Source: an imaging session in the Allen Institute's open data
# A lick-related neuron that was put in charge of the water spout

For twenty minutes, one neuron in a mouse's motor cortex controlled whether the mouse could drink. When the cell was active, a water spout moved toward the mouth. The mouse was rewarded on 82 of the first 84 trials, which looks like mastery of an arbitrary brain signal.

The cell's activity tells a different story. It was tied to licking, and often burst when the mouse worked at the spout, whether or not that earned anything. Many early rewards needed almost nothing from it. Later its burst came to start while the spout was still far away. Then, after one last full-sized burst, it stopped, and with the task by now made harder, the last 13 trials brought no water. A neighbouring cell went on answering the start of each trial about as strongly as before.

## The circuit and the task

The recording comes from the upper part of layer 2/3 of primary motor cortex, 125 micrometres deep, in a four-month-old female mouse. Neurons in this layer combine input from the thalamus and other cortical areas and pass it to the deeper cells that project to the brainstem and spinal cord. The mouse carried the calcium indicator jRGECO1a, presumably the source of the signal, which in such mice is largely confined to excitatory pyramidal neurons (Dana and colleagues, 2018). She had apparently also been prepared for studying the noradrenaline system, but nothing here measures noradrenaline.

Twenty cells picked by the experimenter were followed about 19 times a second. Activity is given as the percentage by which a cell brightened above rest, and changes as points on that scale. A "burst" is a rise above 50%, presumably many spikes. The mouse sat head-fixed in a tube, so there is no running to relate to the cells. Her earlier training is not recorded.

Each trial began with the spout withdrawn and a tone. Whenever one chosen cell, the conditioned neuron, exceeded a brightness threshold, the spout stepped closer, and the brighter the cell, the faster it came. Eleven steps covered the 7 mm to the mouth. If the spout arrived within ten seconds, a lick released water. The next trial then waited for the cell to quieten. Licks registered only when the tongue touched the spout, so licking at the air was invisible.

It has been known since Fetz's work in monkeys in 1969 that reward can raise the firing of a single cortical neuron. This session shows what such control can be made of.

## The early rewards came almost free

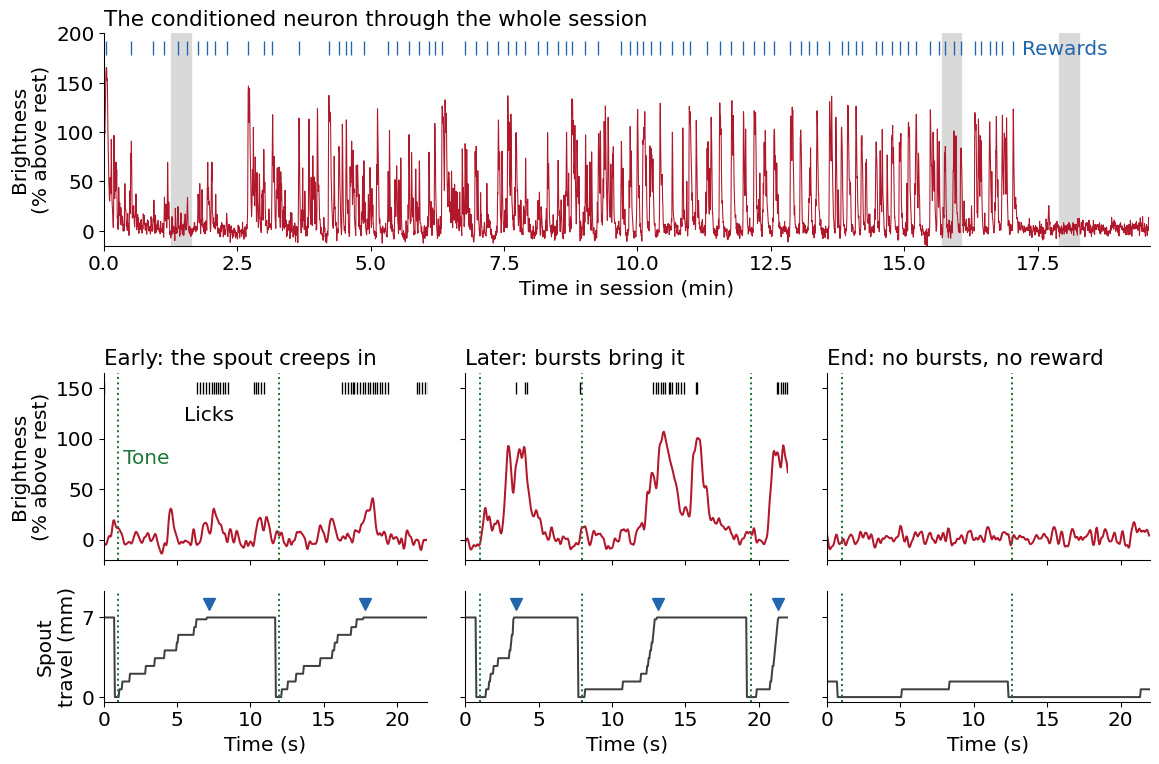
The figure shows the conditioned neuron across the session, with the three grey stretches enlarged below. After two strong opening trials the cell became nearly quiet, yet the rewards continued.

The threshold sat only about 7% above the cell's resting brightness, while the resting signal jittered by about 10% from frame to frame. Roughly a quarter of resting frames therefore counted as activity. The spout crept forward at 1.3 to 1.8 steps a second with the cell at rest, enough to arrive before the deadline. A burst drove it at 15 to 19 steps a second.

On the nine rewarded trials among trials 3 to 12, 86% of the steps were taken while the cell was near rest, and only two arrivals coincided with a burst. The share of such free steps fell to 52% in trials 13 to 36, 40% in trials 37 to 60 and 19% in trials 61 to 84. In that last block a burst was under way at all 23 arrivals. The experimenter raised the threshold at trial 73, which slowed the creep to 0.6 steps a second, and the mouse still won 11 of the next 12 trials.

A nearly constant success rate thus hid a change in who did the work. The resting jitter is probably mostly photon noise, perhaps with a few isolated spikes. For most of the session, a burst only brought the water sooner.

## The conditioned neuron bursts with licking

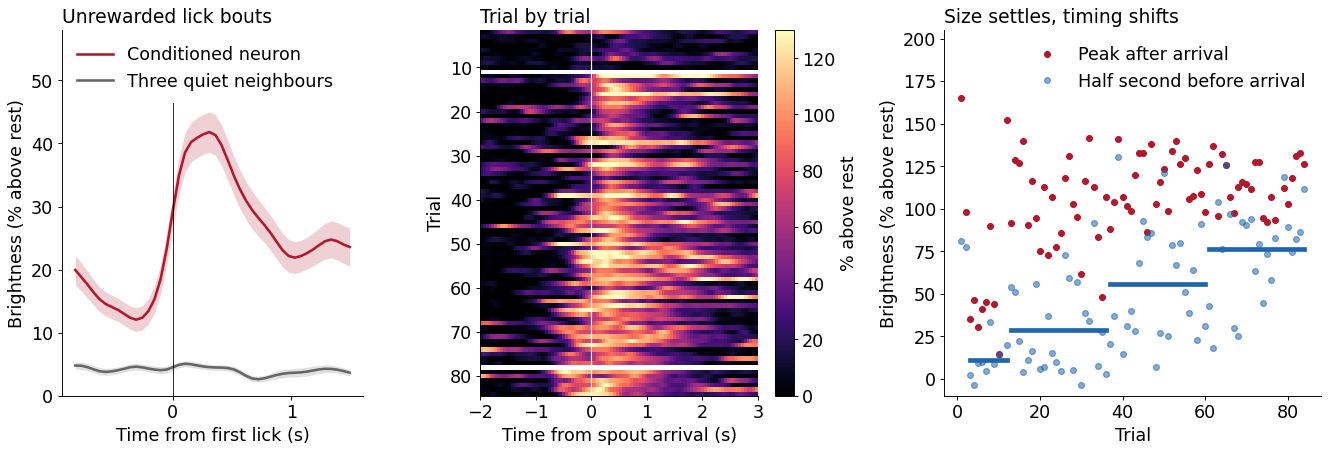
Activity before a reward says little about what this cell represents, because the task makes its activity cause the reward. The informative period comes afterwards, when the spout is parked at the mouth and the cell can no longer move it. The mouse drank at about six licks a second for a median of 1.25 seconds, then often returned to the spout in short, unrewarded bouts.

The conditioned neuron brightened on 85% of these 110 extra bouts, by 26 points on average (left panel). Its rise was half complete at about the first tongue contact. All 51 bursts that began during this waiting period started within half a second of a lick, against 65% for randomly chosen moments in the same periods.

The link did not run equally well the other way. Only about half of the extra bouts brought a full burst, and longer bouts brought no larger response. In trials 3 to 10 the mouse licked the approaching spout for about a second while the cell stood at only 10%. The cell therefore follows something that often accompanies licking, and does not simply count licks.

Much of its output was useless to the task. A typical burst lasted 1.9 seconds, including the slow decay of the calcium signal, about three times as long as the spout needed for a full-speed trip. Over trials 13 to 84, 88% of the burst signal fell in the 72% of the time when it could not advance the spout, partly because a burst soon ends the approach. Activity after the reward even held the trial open, for up to 27 seconds against a minimum of 2.6.

The cell was not alone. Ten of the other 19 cells also brightened reliably at the extra bouts. Mouse frontal cortex is known to contain a tongue and jaw motor region whose neurons encode licking (Mayrhofer and colleagues, 2019), and these cells probably share in that network. Whether they carry a command to the mouth, sensation from it, or a posture that accompanies licking cannot be told here.

Licking also moves the brain, and image movement, logged once a second, predicted 22% of the conditioned neuron's variation. But the average shift around a reward was only half a micrometre, and a sustained shift of about three micrometres changed the cell's resting brightness by less than 4%. Several neighbours stayed flat during licking. Sideways movement or a general glow from the surrounding tissue cannot plausibly double this one cell's brightness.

## Its response switched on in one trial

The middle panel shows an abrupt change. In trials 3 to 10, the cell peaked at a median of 42% after the spout arrived. Trial 11 was the first failure, marked by the upper white line. On trial 12 the cell reached 152%, and over trials 12 to 19 its median peak was 121%. It stayed near that size until the last reward.

Drinking hardly changed, from 9.0 to 9.9 licks in the two seconds after reward, and across the jump the image moved by about a tenth of a micrometre. Nine other cells active during or just after drinking also surged on trial 12, from an average of 17% to 44%, but they were back at 19% over the next seven trials. The lasting change was more selective. The conditioned neuron's average response in the first second of drinking grew 4.5-fold, while three of the nine grew 1.5- to 3-fold and six changed little or declined.

The cell had already produced large bursts on the first two trials, so it was recovering a response that it already possessed. That argues against a slow build-up of new synaptic strength. One guess is that the missed reward prompted a more forceful or differently aimed mouth movement, which recruits this cell strongly and which a contact sensor would not distinguish. Another is a surge of arousal that outlasted trial 12 in a subset of cells. With only one such event, the timing after the failure could also be coincidence.

## The burst began further ahead of the water

Once the large response had returned, its start changed more than its height. The median peak was 105% in trials 13 to 36 and 114% in trials 61 to 84. Activity in the half second before the spout arrived, however, rose from 28% to 56% to 76% across the three blocks (blue bars, right panel). No other cell gained more than 10 points in that window. The burst's lead over the arrival doubled, from 0.34 to 0.70 seconds. It grew longer too, from 2.0 to 2.8 seconds, and on average still peaked 0.2 to 0.3 seconds after the water.

In the first of these blocks the burst typically began when the spout had already crept 7 of its 11 steps. In the last it began after only 2, and this was already true before the threshold was raised. The cell went from bursting when the spout was nearly there to fetching it from far away. The longer lead and the larger signal before arrival are partly other views of the same fact.

The evidence for a new skill is modest, though. Median time to arrival was 5.8 seconds in trials 3 to 12, then 3.4, 3.6 and 1.9 seconds in the three blocks, but trials varied so much that the trend after trial 12 was not statistically reliable. Neither was the rise in how often the waiting cell burst, from 0.21 to 0.35 times a second. The burst also never locked to the tone. The middle half of the winning bursts began between 0.7 and 4.2 seconds after it, and 11 of 62 had begun before it sounded.

Growth of activity before reward has also been reported in conditioned motor cortex neurons of rats (Garcia-Garcia and colleagues, 2020). The simplest explanation here is that the mouse began her licking movement at a spout still out of reach, and the movement brought the neuron with it. In keeping with this, her tongue typically met the spout a tenth of a second before it arrived, even late in the session when it came quickly. But that lead was the same in all three blocks and licks at the air went unrecorded, so the neuron may instead have come to fire ahead of the tongue.

## The neighbours divide up the act of drinking

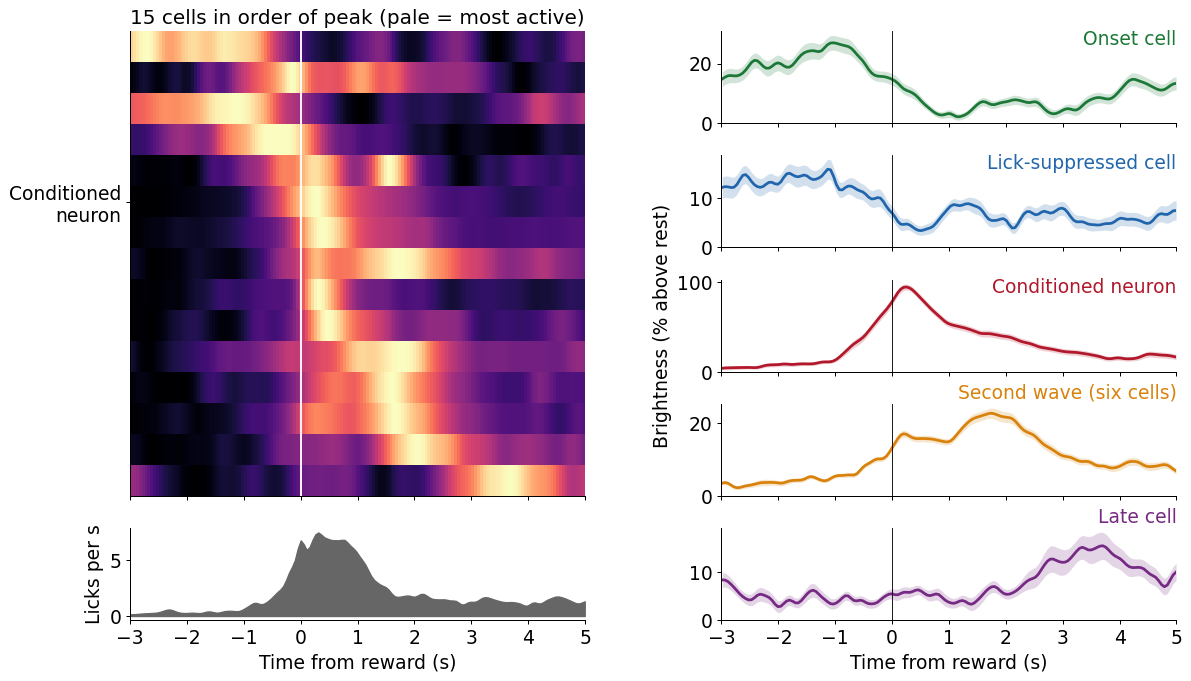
Fifteen of the 20 cells changed their activity around the reward beyond what chance alignment produced, and together they covered about five seconds. The heat map orders them using half of the trials and displays the other half. Their order was reproducible, with a rank correlation of 0.87 between alternate trials and 0.84 between the early and late halves of the session.

Four cells peaked during the approach, from 1.2 to 0.2 seconds before the water, the earliest of them on a broad plateau. Four more, including the conditioned neuron, peaked in the first half second of drinking. Six formed a second wave, 1.5 to 2.1 seconds after the reward, several of them with an earlier peak as well. One cell peaked at 3.6 seconds.

Two approach cells gave warning of the winning burst. In the half second or so before it began, they stood at 27% and 16%, compared with 18% and 7% at the same delay after the tone on trials when the mouse was still waiting. They may take part in preparing the movement, although coming first does not show that they drive the conditioned neuron.

The second wave is the surprise, because these cells were most active after rhythmic drinking had largely ended. They do not seem to be a simple stop signal. The timing of their peak did not follow the end of drinking from trial to trial. Taken together, the six rose by 9 points after the last rhythmic lick if the tongue touched the spout again within a second, and by an unreliable 3 points if it did not. A plausible guess is that they accompany the irregular mouth movements that follow a drop, such as probing for more. The order of the cells may therefore mirror a series of actions, with no need for a chain of local connections to generate it.

## Some cells go quiet when the mouse drinks

One of the approach cells, called the onset cell here, was the most dependable responder at the start of a licking bout. It brightened on 92% of the extra bouts, by 25 points on average, and more strongly after longer pauses. Yet during the steadiest licking of all, the drinking itself, it fell from 24% to 4%. It declined on 89% of rewarded trials. This cell appears to signal the beginning of a bout and to drop out once the rhythm is running.

A second cell was suppressed by licking of either kind. It was active during the wait, fell from 13% to 6% during drinking, and dipped by 5 points at the extra bouts. Its waiting activity also faded over the session: between the tone and the conditioned neuron's burst, it stood at 19% in trials 13 to 36 and 6% in trials 61 to 84. Its dip during drinking faded along with it while brain movement grew, which argues against a movement artefact. Two further cells showed dips of 3 to 5 points, small enough that movement could account for them.

The onset cell's fall may be no more than a brief response dying away. For the second cell, local inhibition recruited by the licking cells could produce the dip, as could the withdrawal of an input present only during waiting. Calcium imaging shows the loss of activity but cannot separate these causes.

## The bursts stopped while the tone still got through

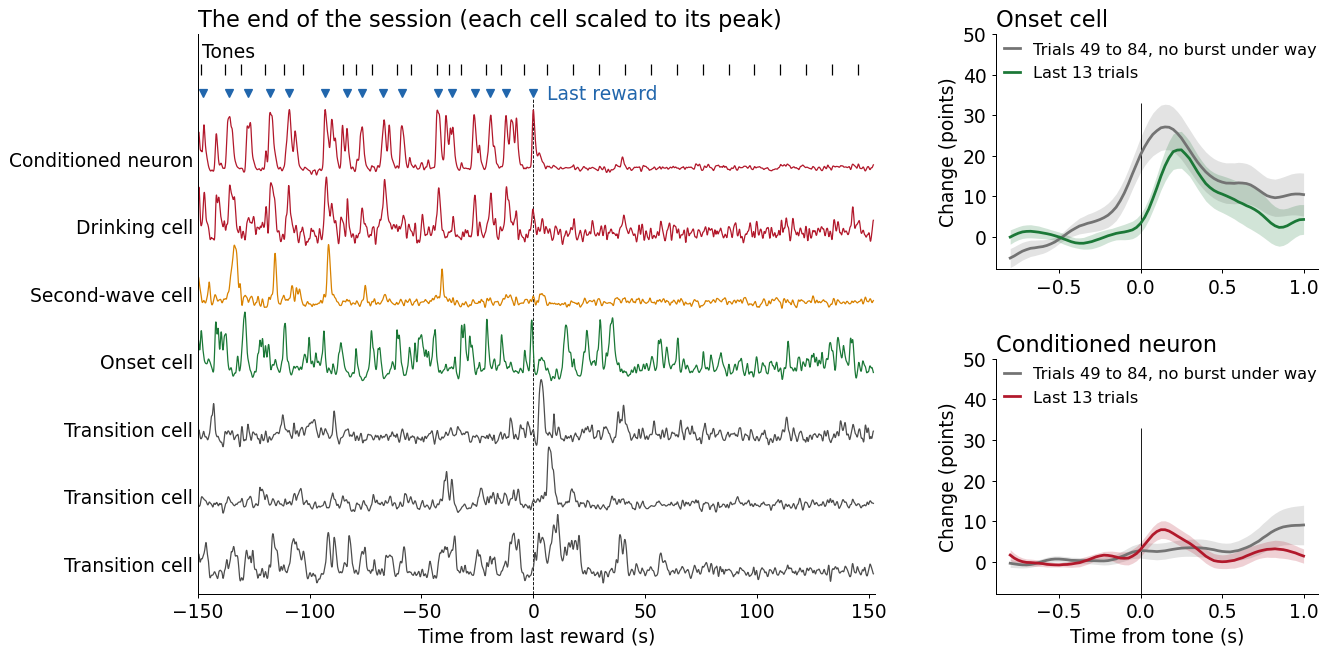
The conditioned neuron produced 19 bursts in the two and a half minutes before the failures began, and none in the final two and a half minutes. Its longest earlier interval between bursts had been 42 seconds. The last burst was full-sized, so the cell did not fade away. With the threshold now higher and the cell's resting brightness about 5% lower, the creep slowed to 0.2 steps a second, and the spout never got even halfway. Twelve trials ran out of time, and the session was stopped during the thirteenth.

The field of view had not been lost. Median resting brightness across the cells changed by less than 1%, and the image shifted sideways by only about a micrometre. The quietening was uneven. Fluctuations in the conditioned neuron fell to 6% of their former size and those in the nine other drinking and second-wave cells to a median of 34%, which left both at a similar floor of 2 to 3 points. The remaining ten cells kept 66%.

The onset cell kept 81% of its fluctuations and still rose at the start of 12 of the last 13 trials, peaking a quarter of a second after the tone. Its average response was 17 points, against 21 on those of trials 49 to 84 that began with no burst under way. The conditioned neuron barely answered the tone in either period, by 3 points earlier and 4 during the failures. What it lost were the bursts that came in their own time. Auditory go cues are known to reach motor cortex through the midbrain and thalamus (Inagaki and colleagues, 2022). Here, news of the trial's start, whether from the tone or the resetting spout, still reached layer 2/3.

The transition had a signature of its own. Three cells, one of them from the second wave, produced their largest events of the whole session about 4, 8 and 11 seconds after the last reward. This was noticed after the fact and happened once. A bout of grooming or a change of posture would be a natural explanation.

The mouse may have stopped trying. Licking in the two seconds after reward had already slipped from 9.1 licks in trials 13 to 36 to 7.3 in trials 73 to 84, and the brain moved less during the failures. Satiety after 82 rewards is the obvious guess, though fatigue or the harder threshold may have contributed. Yet the onset cell was still occasionally active between tones, so she may have gone on licking at the air in a way that no longer recruited the conditioned neuron. Some of the silence is also a consequence of failure, because cells that respond to drinking had no drinking to respond to.

## What one session can tell

These are 20 hand-picked cells in one mouse, so their proportions do not describe motor cortex as a whole. Their signals include some light from the surrounding tissue. The face was filmed and a quiet period was imaged before the task, but neither the films nor that period's cell traces were available. The spout was never disconnected from the cell during the trials, which would have helped separate learning from a drift in motivation.

Within those limits, the conditioned neuron remained tied to licking for as long as rewards came. The best guess is that control of the spout came from starting an existing action earlier, and ended when she gave up or changed that action.

